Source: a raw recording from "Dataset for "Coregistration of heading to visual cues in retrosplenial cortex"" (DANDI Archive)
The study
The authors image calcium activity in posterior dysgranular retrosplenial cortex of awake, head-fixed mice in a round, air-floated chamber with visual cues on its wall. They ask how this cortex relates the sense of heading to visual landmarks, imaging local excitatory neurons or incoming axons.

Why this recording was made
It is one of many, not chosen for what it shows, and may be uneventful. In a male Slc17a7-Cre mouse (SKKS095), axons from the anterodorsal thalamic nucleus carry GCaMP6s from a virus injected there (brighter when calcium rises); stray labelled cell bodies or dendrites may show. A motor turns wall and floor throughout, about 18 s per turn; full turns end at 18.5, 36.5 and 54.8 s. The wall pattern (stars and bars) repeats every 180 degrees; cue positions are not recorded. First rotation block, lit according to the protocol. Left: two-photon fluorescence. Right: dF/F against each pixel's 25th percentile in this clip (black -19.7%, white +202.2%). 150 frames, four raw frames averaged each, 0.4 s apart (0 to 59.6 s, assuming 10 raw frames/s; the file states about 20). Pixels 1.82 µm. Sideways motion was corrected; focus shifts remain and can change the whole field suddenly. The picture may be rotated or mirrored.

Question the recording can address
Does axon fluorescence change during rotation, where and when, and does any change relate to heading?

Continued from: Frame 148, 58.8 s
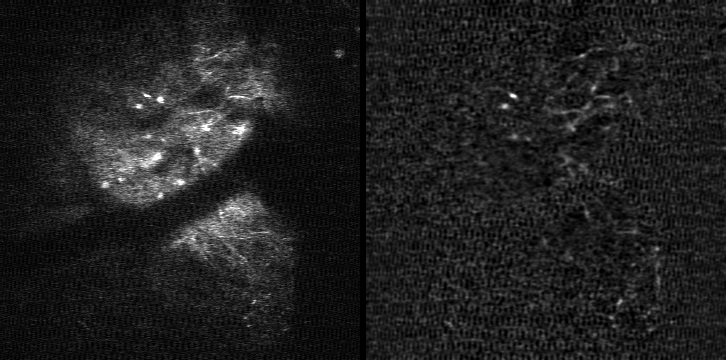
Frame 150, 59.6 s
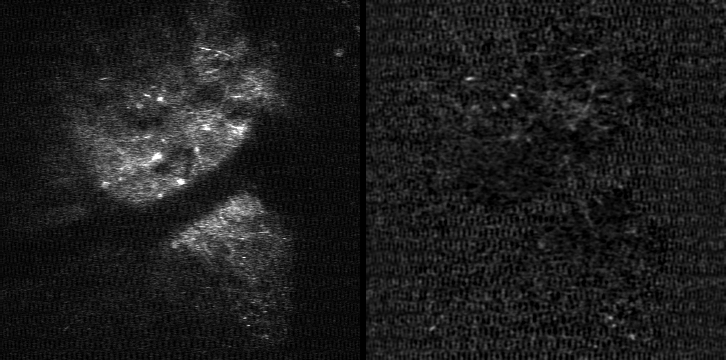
The branching network in the upper field breaks up within 0.8 s, so passing focus probably explains much of its appearance at 58.0 to 58.8 s. At 59.2 s its forks are partly redrawn rather than evenly dimmed, and by 59.6 s most have blurred into haze, while the segment across the dark band is only a trace. One of the paired compact bodies softens as the short outer fibres sharpen and a new short process appears beyond the somata. GCaMP6s clearing calcium would not redraw so many structures, though some real decay could be mixed in.

The clip ends about 95 degrees into the fourth turn. Its clearest calcium transients came from several different dendrite-like arbors, probably of stray cortical neurons, some of which fired two or three times at angles that did not repeat consistently. The thalamic axon felt rose and fell by 10 to 20% many times, usually in both fields at once, but not at a repeated heading or half-turn. Small patches of felt about 9 µm across, taken separately, showed no consistent tuning from turn to turn either. That does not rule out tuning: boutons with different preferred directions could cancel even within a patch, and focus drift could hide weak responses.

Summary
Head-direction axons from the anterodorsal thalamus form a dense GCaMP6s-labelled felt in superficial retrosplenial cortex, split by a dark band that is probably a vessel shadow. In other work, vestibular input and landmarks update this thalamic signal, and the thalamus and retrosplenial cortex stay in step when a visual cue is rotated (PMC10932540); here the head is fixed while the surroundings turn. The felt rose and fell by 10 to 20%, usually in both fields at once, after starting about 28% above baseline and falling over a second or two. Calcium, focus and out-of-focus light could all contribute.

The clearest transients came from smooth, forking arbors, probably dendrites of several stray cortical neurons. A set of branches fired at 2.8 s. One upper-field arbor fired at about 15 and 23.6 s with a forked segment across the band; a differently shaped one fired at 35.6 and 40.0 s. A lower-field arbor fired at about 10.4, 47.2 and 52.4 s, and a kinked process at 18.8 and 40.4 s. Declines with time constants of about one to two seconds suit calcium clearing after bursts. The tissue also moved in depth repeatedly, notably at 32.4–33.2 s, and the last branches broke up by 59.6 s, mostly through passing focus.

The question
Partly. Fluorescence changed during rotation, but most strongly in dendrite-like arbors rather than identified thalamic axons. The 15.2 s frame shows this in the upper field and the 52.8 s frame in the lower field.

No heading link is established. The first upper arbor's onsets were near a half turn apart, but it was quiet near 5–6 s and at 33.2 s, where the repeating cues predict a response. The second upper arbor fired twice a quarter turn apart. The lower arbor fired at nearly the same angle at 10.4 and 47.2 s, but not at that angle in the turn between, and again about 100 degrees later at 52.4 s. Neither the average felt nor small patches of it outside the arbors repeated with heading, or every half turn, across three turns. The same comparison would have found tuned changes of 10 to 20% had they been widespread. Weaker, sparse or finely mixed tuning of boutons remains possible, and focus drift or noise could hide it.

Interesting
1. Three arbors each fired more than once along the same branches. In mouse visual cortex, apical tufts of layer 5 neurons show mainly widespread, highly correlated calcium transients (PMC6974354), so each arbor is probably one neuron's tuft. Shared calcium is fairly secure; single-cell identity is only moderately so. A z-stack with tracing, plus faster imaging and soma recording, would test it.

2. How cortical neurons came to carry the label is unknown. Retrosplenial layer 6 cells project back to this nucleus (PMC10932540) and might take up virus there, or some virus types can cross from axons into their target cells (PMC10504749). Both are guesses. Histology of the injection site and of the labelled cell bodies would separate them. Their irregular bursts might follow movement or arousal; aligning them with locomotion, whisking and pupil size would test that.

3. Several compact round bodies, about 10 to 17 µm across, stay bright at nearly the same places from 0.0 to 59.6 s. Many sit at the display ceiling for much of the clip, so any transients in them could be hidden. They could be overfilled or unhealthy GCaMP cells, axonal swellings or autofluorescent cells. Their persistence is clear, their identity unknown. Imaging at a calcium-insensitive wavelength, checking unlabelled tissue and staining afterwards would distinguish them.

